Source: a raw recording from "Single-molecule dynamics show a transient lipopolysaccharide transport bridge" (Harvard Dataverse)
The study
The authors label one subunit at a time (LptA, B, C, D or E) of the machine that carries LPS from the inner to the outer membrane, and record single molecules by TIRF microscopy, which lights only the side of each cell next to the coverslip. Cells are inferred to be live Escherichia coli.

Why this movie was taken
It is one of several recordings of labelled LptB in cells carrying an arabinose-inducible LptC-LptA fusion protein; this one is induced, others are uninduced controls. Its frame interval is in the range used for spot lifetimes. Grey is LptB, the cytoplasmic ATPase of the inner-membrane complex (dye unknown; subunit inferred from strain numbers). Cell outlines are not shown. No stimulus during filming. 150 frames, 0.50 s apart, 0 to 74.8 s, the start of a 200 s recording. The view is a spot-rich 30.7 µm crop, 0.080 µm per pixel, smoothed, static background subtracted, fixed contrast, without drift or bleach correction. Brightness and spot counts cannot be compared between movies. Spots can also vanish by bleaching, blinking or leaving the lit zone; some may be dye on the glass.

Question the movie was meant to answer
How long do labelled LptB spots last when the LptC-LptA fusion is induced, compared with the uninduced control?

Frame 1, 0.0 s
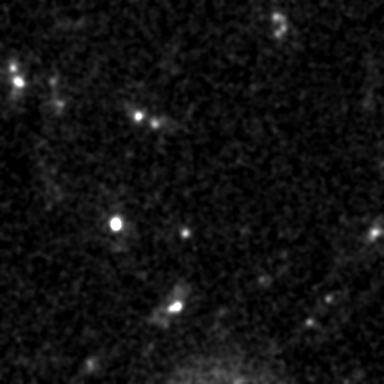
Each LptB spot that stays put probably marks an inner-membrane LPS transporter held in place by a bridge to the outer membrane. From other work, two LptB subunits sit on the cytoplasmic face of LptF and LptG, and their ATP hydrolysis drives LPS out of the inner membrane, through LptC, along periplasmic LptA, to LptD-LptE, which inserts it into the cell surface. Outer-membrane proteins barely diffuse, so a bridged complex should be nearly immobile, while unbridged LptB2FG should wander in the inner membrane and smear into haze. Fusing LptC to LptA joins two parts of the bridge covalently, so LptB dwell time should test whether the LptC-LptA contact is where bridges come apart.

At the start, roughly fifteen compact LptB signals are present. Some lie within faint elongated haze, notably the bright spot with haze on both sides and the neighbouring pair above it; that haze may be mobile LptB or out-of-focus molecules in the same cell. The brightest, round spot could hold several dyes, since each transporter carries two LptB copies, or be a cluster or dye on glass. An isolated spot without haze cannot be assigned to a cell. One frame cannot separate bridged molecules from paused ones; persistence will.

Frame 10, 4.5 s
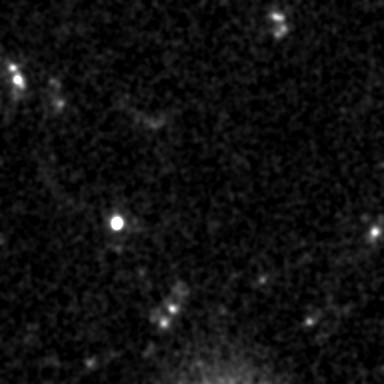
LptB is exchanging between stationary and unlocalised states in some places and holding still in others. The brighter member of the pair vanishes within the first second, while its partner weakens until mostly a shifting elongated haze remains. That haze persists and changes shape between frames, which supports mobile LptB wandering in one cell's inner membrane. The isolated signal stays fixed until 4.0 s and is gone by 4.5 s, an abrupt loss expected of a single dye.

In the haze-flanked cell, a new compact LptB signal appears by 1.0 s beside the original and stays in place, though it flickers. This is probably a wandering complex captured into a bridge, but recovery from a dark state would look the same. The elongated original loses one lobe between 3.0 and 4.0 s, so it probably held at least two molecules.

None of these losses shows a spot moving away, so bridge release cannot be told from bleaching. The brightest spot and the pair near the left edge hold their positions, as anchored complexes should, but dye on glass would too.

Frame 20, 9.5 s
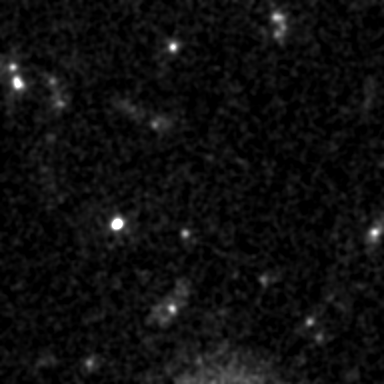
LptB is probably being captured from the mobile pool, and this time the approach is partly visible. In a region empty at 4.5 s, near the top, a dim signal appears at 6.0 s, shifts by about 0.4 µm and weakens at 7.0 s, then becomes compact at 7.5 s, reaches full strength by 8.5 s and stays put. A wandering LptB2FG that slows as it joins a bridge would look like this. A recovered dye would more likely switch on already sharp, but a molecule settling on the glass is not excluded.

That contrast is visible now: at the isolated site that went dark at 4.5 s, LptB returns at 9.5 s, already sharp, equally bright and within about 0.02 µm of its old position. The same dye probably sat in a dark state for 5 s, so that loss was neither bleaching nor release, and scoring it as an end would cut one hold in two.

In the haze-flanked cell, one of the two compact signals is lost by 5.0 s while its neighbour and the haze remain, so mobile and held LptB seem to coexist there. Release or bleaching could explain the loss. The elongated haze above still carries a weak spot close to where the dimmer member of the pair was, so that LptB may never have left.

The brightest spot and left-edge pair hold still, outlasting several dimmer signals that flicker.

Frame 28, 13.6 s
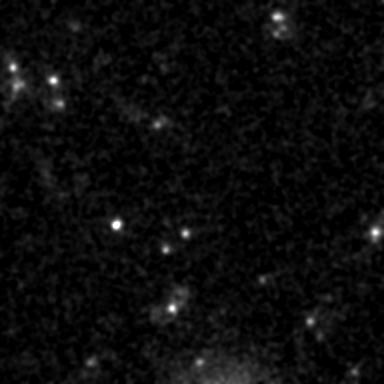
The LptB near the top, apparently the one seen arriving by about 8 s, is lost after holding for about 4 s. It is sharp and fixed until 11.5 s, then drops to about 60 per cent of its brightness while shifting 0.3 to 0.4 µm by 12.6 s, and is gone at 13.6 s. It never blurs: its width stays that of a single point through 13.1 s. A complex working loose from its bridge could move like this, but so could the loss of one of two nearby dyes followed by the other, so this one event reports release only weakly.

At the left edge, the brighter LptB spot loses most of its signal between 10.0 and 13.1 s, leaving an irregular patch, so it probably held several molecules and no longer counts as a stable anchor. Its partner stays. The brightest spot also loses part of its signal at about 13 s without moving, as bleaching of one dye among several would do. In the hazy patch beside the left-edge pair, a weak spot brightens by 11.0 s and holds, perhaps another capture or a dye recovering. Below, a changing streak about 4 µm long fits mobile LptB within a cell.

The isolated LptB that returned at 9.5 s persists; another lights up near it at 13.1 to 13.6 s.

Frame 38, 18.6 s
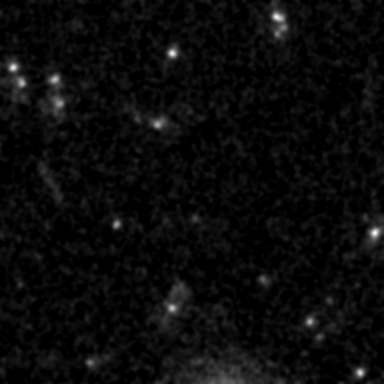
Held and wandering LptB still coexist. In the haze-flanked cell one spot stays fixed while the surrounding haze reshapes. The long streak near the left side shifts between a thin line and a broader smear, as expected of molecules sweeping through the inner membrane.

Near the top, LptB is faintly back by 14.1 s, only half a second after it vanished and about 0.3 µm away, then moves about 0.4 µm and is sharp by 15.6 s and nearly stationary. This is probably another capture into a bridge, and the short gap makes it likely to be the same molecule. At the left edge, the irregular patch gathers into a compact spot by 15.1 s, so its earlier loss left LptB that could be held again.

The brightest spot loses more than half its signal in a single step between 16.6 and 17.1 s, leaving a dim residue in place. It therefore held several dyes, and bleaching fits best. Of two isolated neighbours, the one that lit at 13.1 s is gone by 14.1 s, and the older one, whose dye had already gone dark and returned once, switches off between 17.6 and 18.1 s. Neither visibly disperses, so their endings do not report bridge lifetime cleanly.

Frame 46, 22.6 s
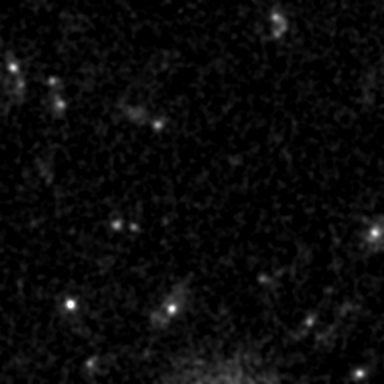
LptB near the top ends a second stationary episode, and here the end looks more like release than the first one did. It is sharp through 20.1 s with a slow drift of about 0.2 µm, halves at 20.6 s without broadening, stays compact at 21.1 s, and at 21.6 s becomes a smear lying about 0.5 µm away, gone by 22.1 s. The smear is what a complex freed into the inner membrane during one exposure would leave; the halving before it could be one of two dyes bleaching. The hold lasted about 4 to 5 s.

The haze-flanked cell keeps one LptB fixed while haze shifts from mainly one side to both, so a held molecule and a mobile pool persist together. At the left edge, the spot that gathered at 15 s falls to about a third between 21.6 and 22.1 s, while its partner does not change.

Near the lower right corner, LptB dims at 19.1 s while shifting, is lost at 19.6 s, reappears about 0.35 µm away at 20.6 s and settles by 22.1 s close to its earlier place. A brief escape and recapture fits that movement; blinking cannot be excluded, and either way the gap would split one dwell time into two.

At 22.6 s a very bright isolated spot appears already sharp, with no visible approach, possibly dye landing on glass. A dimmer one also appears beside the residue of the former brightest spot; neither is yet evidence of capture.

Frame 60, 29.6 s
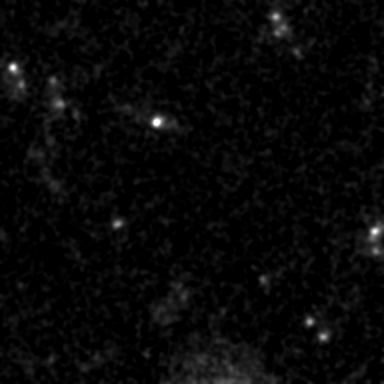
The haze-flanked cell loses its long-held LptB while its mobile pool remains. The compact signal, fixed within about 0.04 µm since the first frame, is still sharp at 28.6 s, half as bright at 29.1 s and gone by 29.6 s, so it was held for at least 29 s, against about 4 s for the two episodes near the top. Bound LptB may therefore have a broad range of lifetimes. The surviving haze dims slightly instead of gaining the lost signal, so bleaching fits this loss better than release into the same lit membrane.

An isolated LptB near the lower left ends the same way: steady from the first frame, it switches off between 28.6 and 29.1 s with nothing left beside it.

In the elongated cell above, the held signal flickers around a steady level, then roughly doubles between 28.1 and 29.1 s and shifts by only about 0.1 µm. A second LptB captured within the same bridge cluster would fit, as would dye recovery.

Near the upper right pair, a dim LptB appears by 26.1 s and holds. New spots at the right edge and lower right are too recent to call captures.

The very bright isolated spot is gone by 23.6 s, too brief for a stable bridge and consistent with transient dye on glass.

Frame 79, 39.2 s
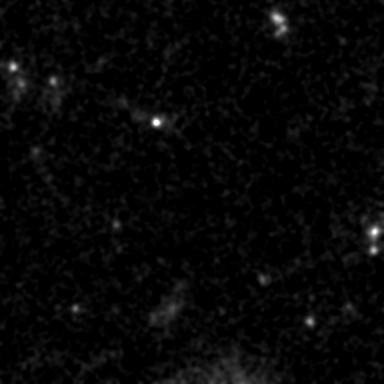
LptB in the long-streak cell near the left side appears to be captured from the mobile pool and then lost. A weak spot at one end of the streak at 30.6 s becomes compact and bright by 32.1 to 32.6 s, shifts about 0.3 µm between 34.1 and 35.6 s, and is still compact at 36.6 s. It is gone at 37.1 s, when a thin line again runs along the cell. This hold of about 4.5 s is close to the episodes near the top, and its shift midway suggests a loose or exchanged attachment. A faint signal back at that end by 39.2 s leaves blinking possible.

In the hazy patch beside the left-edge pair, the lower spot, present since the first frame, holds to 35.1 s and is replaced by haze at 35.6 s, while its neighbour stays compact. A compact signal flashes about 0.5 µm away at 36.6 to 37.1 s, as a freed complex pausing elsewhere would, but haze was already there and does not grow, so bleaching fits as well as release.

In the haze-flanked cell, a weak compact signal is back at the old site from 34.1 to about 39 s, at roughly a third of the earlier brightness; LptB may be stopping there again.

In the elongated cell, bright LptB stays fixed as haze shifts around it, so long holding continues; the right-edge pair also persists. The residue of the former brightest spot drops by roughly 40 per cent at about 32 s, then holds, suggesting that another of its dyes bleached.

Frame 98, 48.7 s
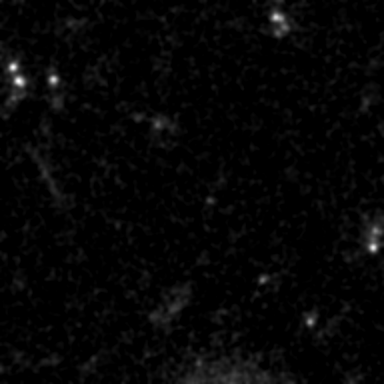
LptB is being captured and lost in different cells at once. At the left edge, mobile LptB probably joined a bridge: the loose patch beside the steady spot is two faint lobes at 40.7 s, becomes compact by 42.2 s and stays in place through 48.7 s. In the neighbouring hazy patch, the held signal doubles abruptly between 44.2 and 44.7 s at the same site, so either another LptB arrived or a dark dye recovered.

The elongated cell loses the extra LptB it gained at 29.1 s. The signal falls between 44.7 and 45.7 s to about the level held before that gain, at the same site. One or more added molecules were thus held for about 16 s, with beginning and end both seen, while an older one stayed. The haze does not brighten, so bleaching competes with release.

The upper LptB of the right-edge pair, fixed since the first frame, drops sharply between 43.7 and 44.2 s, leaving haze. At 44.7 s the residue of the former brightest spot switches off too; its repeated drops without movement mark it as a cluster of dyes bleaching one after another, not a bridge coming apart. In the long-streak cell, the end spot is sharp again from about 40 to 42 s and gone by 42.7 s while the streak persists, so the earlier loss there may have been a blink or one of repeated brief captures.

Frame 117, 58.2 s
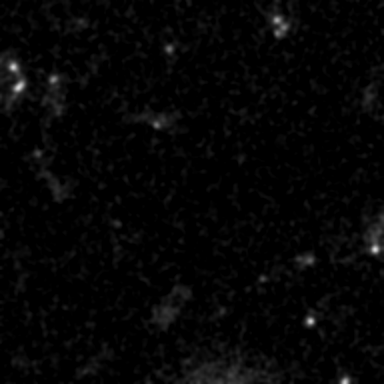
Mobile and held LptB continue to exchange, but one hold looks less secure than before. At the left edge, the gathered LptB breaks into two dim lobes by 51.7 s, becomes compact by 53.2 s, then stretches and shifts about 0.3 to 0.4 µm by 58.2 s, while its partner stays fixed. The earlier reading of a single capture into a stable bridge now looks wrong: several molecules probably pause and move nearby.

At the right edge, a weak compact LptB returns to the upper site from about 49 to 52.7 s, then gives way again to changing haze while the lower one holds. A brief stop by a mobile molecule fits, but the haze does not brighten afterwards, so bleaching is not excluded. In the neighbouring hazy patch at the left, the held signal dims from 55.2 s without clear dispersal.

In the elongated cell, the residue does not fade away but remains as a weak fixed spot to 58.2 s while haze reshapes around it, so some LptB stayed held after the large loss.

Near the top, LptB flashes at 50.7 to 51.2 s, at 53.2 s and again at 57.7 s, bright for no more than about a second each time and within about 0.3 µm. These visits are far shorter than the two earlier 4 s holds close by; mobile LptB may be stopping there without forming a lasting bridge, or one dye may be blinking.

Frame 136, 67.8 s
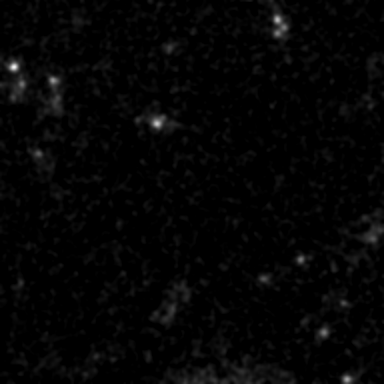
Strongly held LptB is lost at three sites, while another site regains it. At the right edge, the lower LptB of the pair, still bright at 58.7 s, is gone by 59.7 s. It had been held since about 29 s, so its 30 s stay is one of the few with both beginning and end on film. The haze around it dims slightly instead of brightening, so bleaching fits at least as well as bridge release. At the left edge, the shifting LptB weakens by 59.7 s and is a loose patch by 67.8 s, while its partner stays fixed; this supports brief pausing over a stable bridge.

In the elongated cell, LptB brightens sharply at 64.8 s, dims at 66.3 s and is bright again at 67.8 s, at the residue's site. Mobile LptB may be stopping there repeatedly, but dye blinking is as likely.

Toward the lower right, an LptB fixed since the first frame is lost between 60.7 and 61.2 s, a hold of at least 61 s. Another, about 1.5 µm away, seems to be its continuation after a jump, yet both sites are lit from 59.7 to 60.7 s. Probably one molecule was lost as another appeared; the new one holds from 61.2 s. The long-streak cell keeps a weak LptB fixed at one end throughout.

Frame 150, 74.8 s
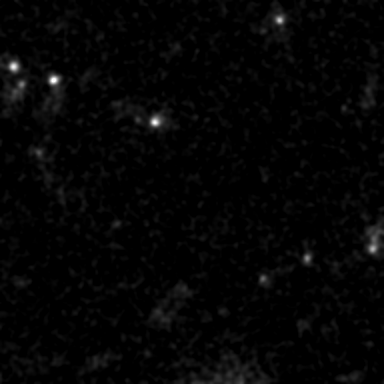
LptB is being held more strongly at two sites and lost at others. In the elongated cell it dims after 67.8 s, then becomes sharp and bright by 73.3 to 73.8 s at nearly the same site, while haze extends mainly to one side. In the hazy patch beside the left-edge pair, the held signal brightens at 70.3 s, weakens, then brightens again from 73.8 s. Repeated capture near a persistent bridge would fit, but so would flickering dyes.

At the right edge, a patch of mobile LptB stays put at 72 to 74 s, and at 74.8 s a second, sharp LptB appears about 0.8 µm from it, within about 0.1 µm of the site that lost its 30 s hold at 59.7 s. A fixed outer-membrane partner catching another transporter would restore the same place; a dye dark for 15 s is the alternative.

Toward the lower right, one LptB weakens at 68.8 s, reappears about 0.7 µm away by 70.3 s and stays: movement and recapture, or replacement. The LptB that arrived there at about 61 s is lost after 74.3 s, a hold of about 13 s.

In the upper right group, two LptB fixed since the first frame are lost, one between 68.3 and 69.3 s and the lower one at about 74 s, their cause unresolved. Near the top, a flash lasting about 1.5 s around 72.3 s is too brief to count as a stable bridge. Long and short holds coexist, but only the uninduced control can show whether the fusion lengthens them.

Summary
LptB is the ATPase that powers LPS extraction. It appears here in two states: compact, fixed signals, probably transporters tethered through a bridge to the outer membrane, whose proteins and LPS are immobile in other work (PMC11912417), and shifting haze that is probably unbridged complexes wandering in the inner membrane. Both coexist to 74.8 s, often in the same cell.

Near the top, LptB settled out of a dim moving signal between 6.0 and 8.5 s, shifted and was lost by 13.6 s, then was held again from about 15.6 to 20.1 s and left as a displaced smear. The haze-flanked cell held LptB from the first frame to 29.1 s, then kept its haze. The elongated cell gained LptB at 29.1 s, lost it at about 45 s while an older molecule stayed, and was bright again at 73.8 s. One left-edge spot stayed fixed and equally bright throughout, as did a dimmer one toward the lower right, while the left-edge neighbour repeatedly gathered, loosened and shifted. Many losses were abrupt. The brightest spot lost signal in place in several drops (about 13, 17, 32 and 44.7 s), a cluster of dyes bleaching, and one isolated dye went dark at 4.5 s and returned at 9.5 s in the same place.

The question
This movie shows holds in induced cells but cannot alone make the comparison. Holds with both ends seen lasted about 4 to 5 s (near the top; long-streak cell), 13 s (lower right), 16 s (elongated cell) and 30 s (lower right-edge spot). Others, lit from the first frame, lasted at least 29 to 74 s or outlasted the movie. Across three induced and two uninduced recordings, newly appearing spots followed the same way stayed visible for a median of about 3 to 4 s in both conditions, and roughly one in ten to one in six lasted beyond 16 s in both. No difference held up when the detection limits were varied. That is not proof of no effect: these lifetimes are not corrected for bleaching, blinking, glass-bound dye or replacement at one site, and haze in several cells fell to about a third to two thirds of its starting level. After the losses checked, the haze did not gain the lost signal, so most endings seen here cannot be counted as bridge release. Whether the fusion stabilises bridges remains open.

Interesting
LptB returned to the same sites. The elongated cell's site and the upper site in the hazy patch brightened and dimmed repeatedly without emptying, and the lower right-edge site was refilled at 74.8 s, 15 s after losing a 30 s hold. LptD lies in clusters in the outer membrane (PMC11912417), so a fixed cluster could recapture transporters, but blinking with dark times of at least 5 s occurs here. Two-colour imaging with LptD, plus fixed cells to measure blinking, would separate them.

Short and long holds coexisted, in uninduced recordings as well as induced ones, so the mixture itself does not need the fusion. Brief holds could be incomplete bridges and long ones complete bridges. I have low confidence in that reading. Lifetime distributions at several frame intervals to correct for bleaching, with and without native LptC, would test it.

The haze-flanked cell kept its haze after 29.6 s but showed only a weak compact signal at the old site, from 34.1 to about 39 s. Bleaching may have removed the label. Alternatively bridging there might be limited by LptA, LptD or LPS; in other work blocking LPS synthesis led to degradation of LptA and LptD, taken to mean that bridges disassemble without their cargo (PMC8727689). Marking cell outlines and altering LPS supply or LptD level would test it.

